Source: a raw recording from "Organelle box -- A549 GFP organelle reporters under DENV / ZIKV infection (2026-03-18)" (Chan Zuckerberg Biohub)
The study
Live human lung adenocarcinoma A549 cells, each well carrying one GFP-tagged organelle marker, were imaged in 3D every 6 h on a spinning-disk confocal, either uninfected or after dengue or Zika virus was added. For this marker there are 8 dengue, 8 Zika and 5 uninfected fields, one well per condition.

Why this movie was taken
It is one field of dengue well C3 in a systematic collection, not chosen for what it shows, and may be uneventful. Left: GFP-tagged VPS35, a marker for retromer/endosomes, as a maximum projection that may not span the whole cell depth, shown with gamma 0.7 and fixed contrast; the brightest parts can saturate. Right: label-free phase, one plane. 0.353 µm per pixel. Only 4 frames, at 0, 6, 12 and 18 h after the first; filming began a few hours after virus was added, dose not given. No channel reports which cells are infected. Cells can move, divide or detach unseen between frames. Bleaching, drift and focus are uncorrected. Fields of one well may overlap and are not independent replicates.

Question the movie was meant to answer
In a well given dengue virus, do the distribution and brightness of VPS35-GFP, and the cells' number and shape, change over 18 h, and if so how?

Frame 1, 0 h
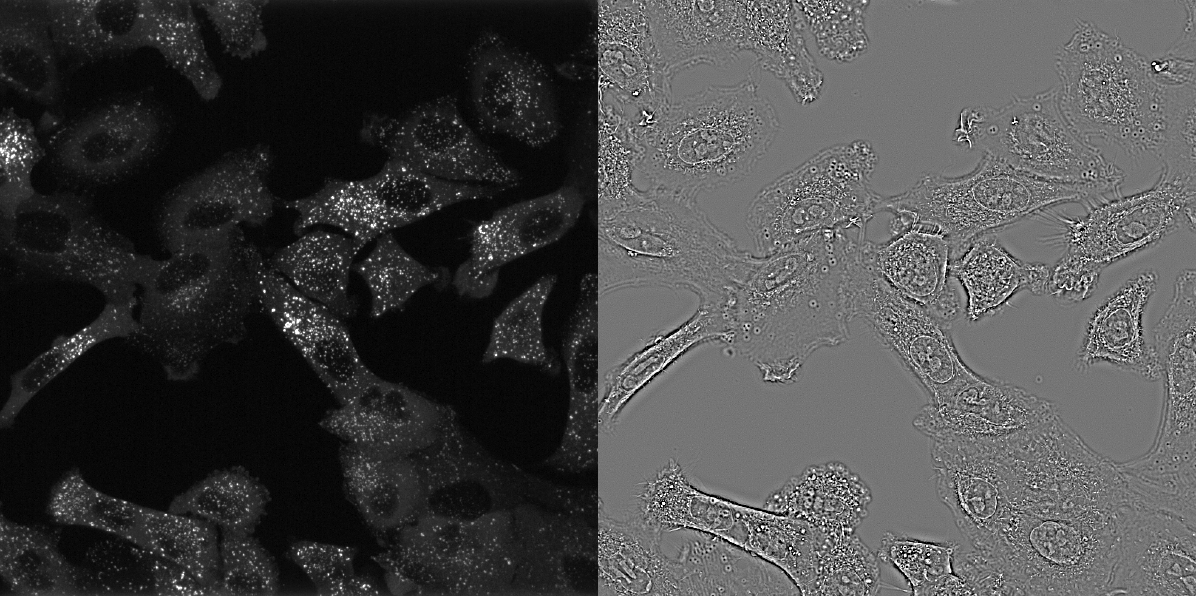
These A549 lung epithelial cells are running their endosomal recycling system, which VPS35-GFP makes visible. VPS35 is the core of retromer, a complex that cycles between the cytosol and endosome membranes, where it helps sort receptors and transporters away from lysosomes and back to the Golgi or cell surface. Both pools show here: discrete puncta, probably retromer-coated endosomes, over a diffuse cytosolic haze that leaves the nuclei dark.

The puncta are scattered in most cells, but in several elongated ones larger, brighter puncta crowd beside the nucleus, as expected where endosomes gather near the microtubule-organising centre. Brightness differs greatly between neighbours. Broad, flat cells look faint and compact ones bright, which may reflect uneven tag expression or simply thicker cytoplasm under each pixel.

Phase shows a subconfluent, mostly well-attached population, with clear nuclei and nucleoli, ruffled edges, thin retraction fibres and open space for migration. I see no widespread rounding or detachment.

Dengue is known to enter by endocytosis, fuse from acidified endosomes and replicate on ER membranes, so infection could disturb this traffic. Virus was added hours ago, but nothing identifies infected cells, so this variation is a starting point, not evidence of infection.

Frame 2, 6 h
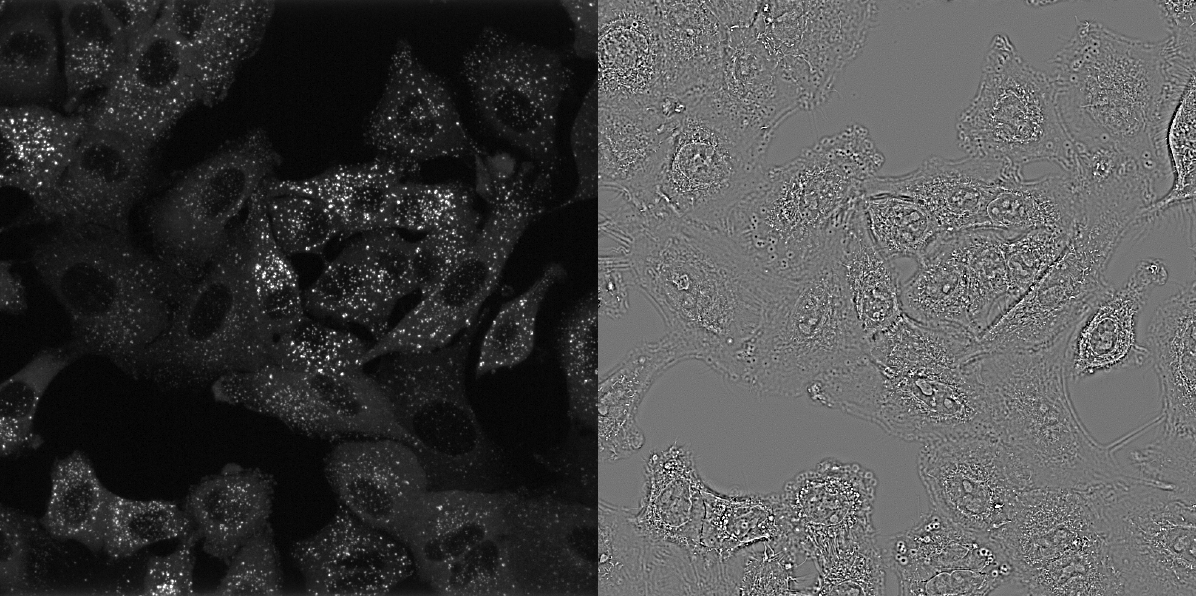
The cells are mainly migrating, spreading and probably multiplying, while retromer stays on discrete endosomes. The area they cover grows from about half to about three-fifths of the field, and roughly 30 nuclei become nearly 40. Cells in the centre have closed much of the open space and now form a tight cluster with small gaps.

Three elongated cells with large, bright, crowded puncta stood at or beside this spot before; now about four such cells sit together. Some may be daughters, which inherit both endosomes and tag level, but the bright cell to the right has left its place and may simply have joined the group. The long strip near the lower edge already seemed to hold two nuclear areas, so the two compact cells there now need not be a new division; shortening or separation of neighbours would do. No mitosis was caught.

VPS35-GFP still marks separate puncta over a cytosolic haze. Some cells keep a dense cluster beside the nucleus and others scatter theirs, so I see no general collapse, swelling or loss of retromer endosomes. The central area looks brighter largely because bright cells have gathered there.

Phase shows attached cells with intact nuclei and no widespread rounding. Overt dengue damage is not evident, though early or mild infection would look the same.

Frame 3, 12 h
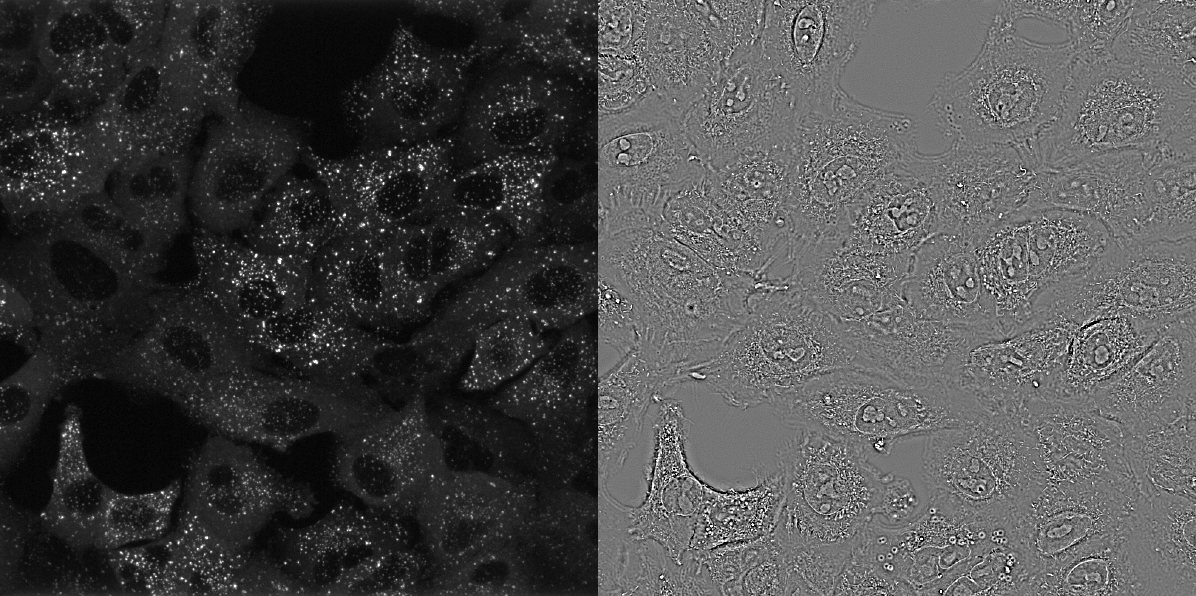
The cells are spreading and closing into a nearly continuous sheet, now covering about three-quarters of the field, and in the brightest cells the retromer endosomes spread out too. Most of the central and right-hand gaps have filled and more nuclei are in view, which fits migration plus proliferation, though no mitosis was caught. Two closely apposed nuclei in the central group already lay side by side at 6 h, so they are probably one binucleate cell, or daughters that have stayed together, rather than the product of a division in this interval.

In that group, the dense clusters of large VPS35 puncta have loosened into more separate spots, some still forming a crescent beside the nucleus, others ringing it or lying over or under it. The area looks less intense because fewer endosomes are packed together: individual puncta are about as bright as at 6 h, which argues against bleaching or lost focus as the main cause. Flattening probably explains much of this, because a thinner cell stacks fewer endosomes under each pixel; a real shift of endosomes away from the cell centre is possible but not shown. The compact cell to the right keeps its fine puncta, and cells around the remaining lower gap are stretched along its edge.

Retromer remains on discrete endosomes, and phase shows intact nuclei without widespread rounding, so no dengue-specific damage is apparent.

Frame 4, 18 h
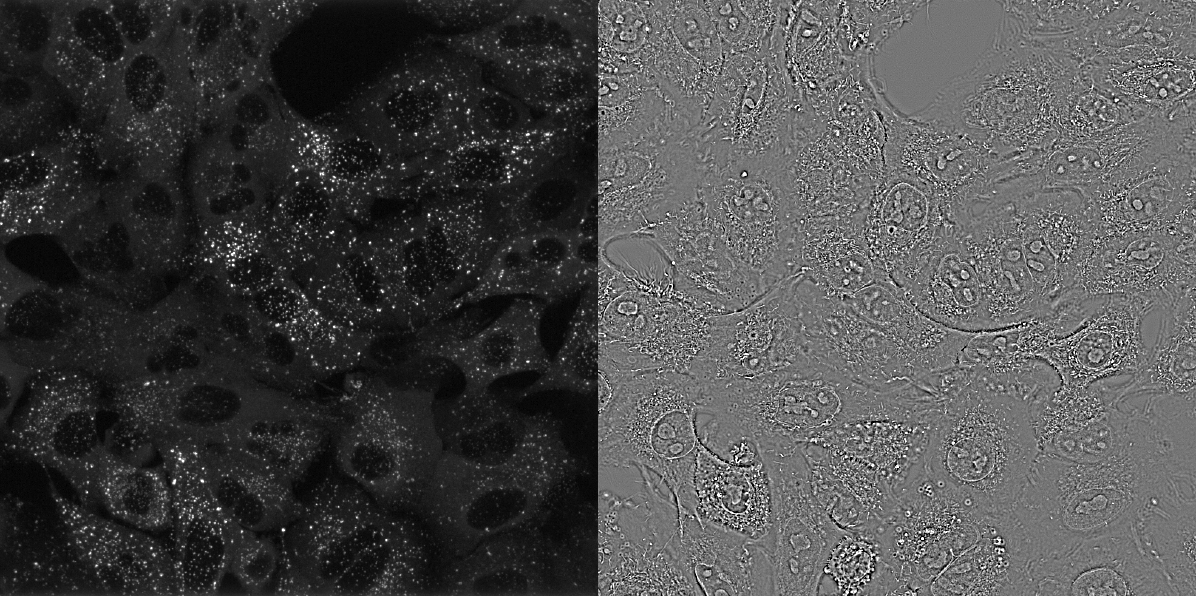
The cells keep remodelling their sheet, and retromer endosomes have regathered in a few of them. Cells have filled most of the lower-left gap and slightly narrowed the upper one, while small openings have appeared at the left and right edges, so neighbours are still pulling and migrating. About 50 nuclei are now in view, against about 30 at the start. That is close to what division alone could supply in 18 h, since a doubling time near 24 h is reported for A549 cells (PMC7781920), although immigration would add to it.

In the central bright group, large VPS35 puncta again crowd on one side of a nucleus, and another bright cell above has a similar cluster. The loosening at 12 h was therefore not a lasting, field-wide dispersal; endosome position probably follows cell shape and microtubule organisation. The apposed central nuclei are still touching, which favours a binucleate cell.

Several faint cells contain lobed areas that exclude the cytosolic haze. A few cells had them at 0 and 6 h too, and in some phase shows a nuclear outline or nucleoli at the same place, so irregular, multilobed or fragmented nuclei are the likeliest reading; vacuoles or membrane-packed cytoplasm remain possible for the others. They appear more often now, but nothing ties them to dengue.

One rounded, coarsely granular cell near the lower edge may be stressed or dying; its nucleus still excludes the haze, so it is probably not rounding for mitosis. Most cells stay attached, with discrete retromer puncta, and nothing in this field singles out a dengue effect.

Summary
Retromer cycles between the cytosol and endosomes, where it helps return receptors and transporters to the Golgi or cell surface instead of lysosomes. In these A549 cells VPS35-GFP shows both pools throughout, as puncta over a cytosolic haze that leaves nuclei dark. At 0 h the cells are subconfluent, and several elongated ones crowd large puncta beside the nucleus. By 6 h cells have gathered into a tight central cluster, bringing strongly labelled neighbours together. By 12 h they have flattened into a nearly continuous sheet with more nuclei in view, and the central puncta are more spread out. At 18 h the sheet is more crowded but still remodelling, and some cells again hold puncta on one side of the nucleus. The loosening and regathering rest on a few bright cells that cannot be followed with certainty, and probably track cell shape and microtubule organisation. Proliferation probably adds cells, although no mitosis was caught and immigration also fits. Most cells remain attached.

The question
Partly: the movie shows change but cannot assign it to dengue. The cells cover about 47, 59, 76 and 80% of the field at 0, 6, 12 and 18 h, and nuclei rise from about 30 to about 50. Many elongated or compact cells become broad and flat. VPS35 stays punctate in every frame; bright clusters loosen up to 12 h and partly regather at 18 h, with no lasting, field-wide dispersal or loss. Individual puncta keep about the same brightness, so the clusters look dimmer mainly because they are less packed, while the cytosolic haze falls by roughly a tenth, as thinner cells would give. One granular cell at 18 h may be dying. Three uninfected fields, all from one well, fill in to a similar extent, also lose some haze, keep their puncta, and in one case lose clustering too. The main changes are therefore ordinary for this culture; a subtle dengue effect is not excluded, because infected cells are not marked and each condition is a single well.

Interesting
1. Strongly labelled cells with large puncta sit together from 6 h onward. They may be related cells inheriting similar tag levels or endosome states, or cells that migrated together; three such cells were already close by at 0 h. The grouping is clear, its cause uncertain. Frequent imaging with lineage tracking, plus endogenous VPS35 staining, would separate these.

2. Some faint cells contain several rounded areas that exclude the haze, a few already at 0 and 6 h and more at 12 and 18 h. In some, phase shows a nuclear outline or nucleoli there, so multilobed or multiple nuclei after faulty division are the likeliest explanation. Side-by-side paired nuclei and some lobed ones also occur in uninfected fields, so this need not be viral. I am fairly sure of the pattern, less of each identity. A DNA dye, a membrane marker and dengue antigen staining, with counts in uninfected wells, would test this.

3. Near the lower edge, phase shows clusters of large, round, refractile vesicles at 6, 12 and 18 h. A compact cell packed with similar vesicles occupied the same place at 0 h and probably flattened into this one. Many of the outlying vesicles have no bright VPS35 punctum on them, which makes retromer-coated endosomes less likely than lipid droplets or lamellar bodies, though swollen late endosomes without retromer remain possible. Identity and any dengue link are guesses. Neutral-lipid and LAMP1 labelling, with dengue antigen, could identify them.

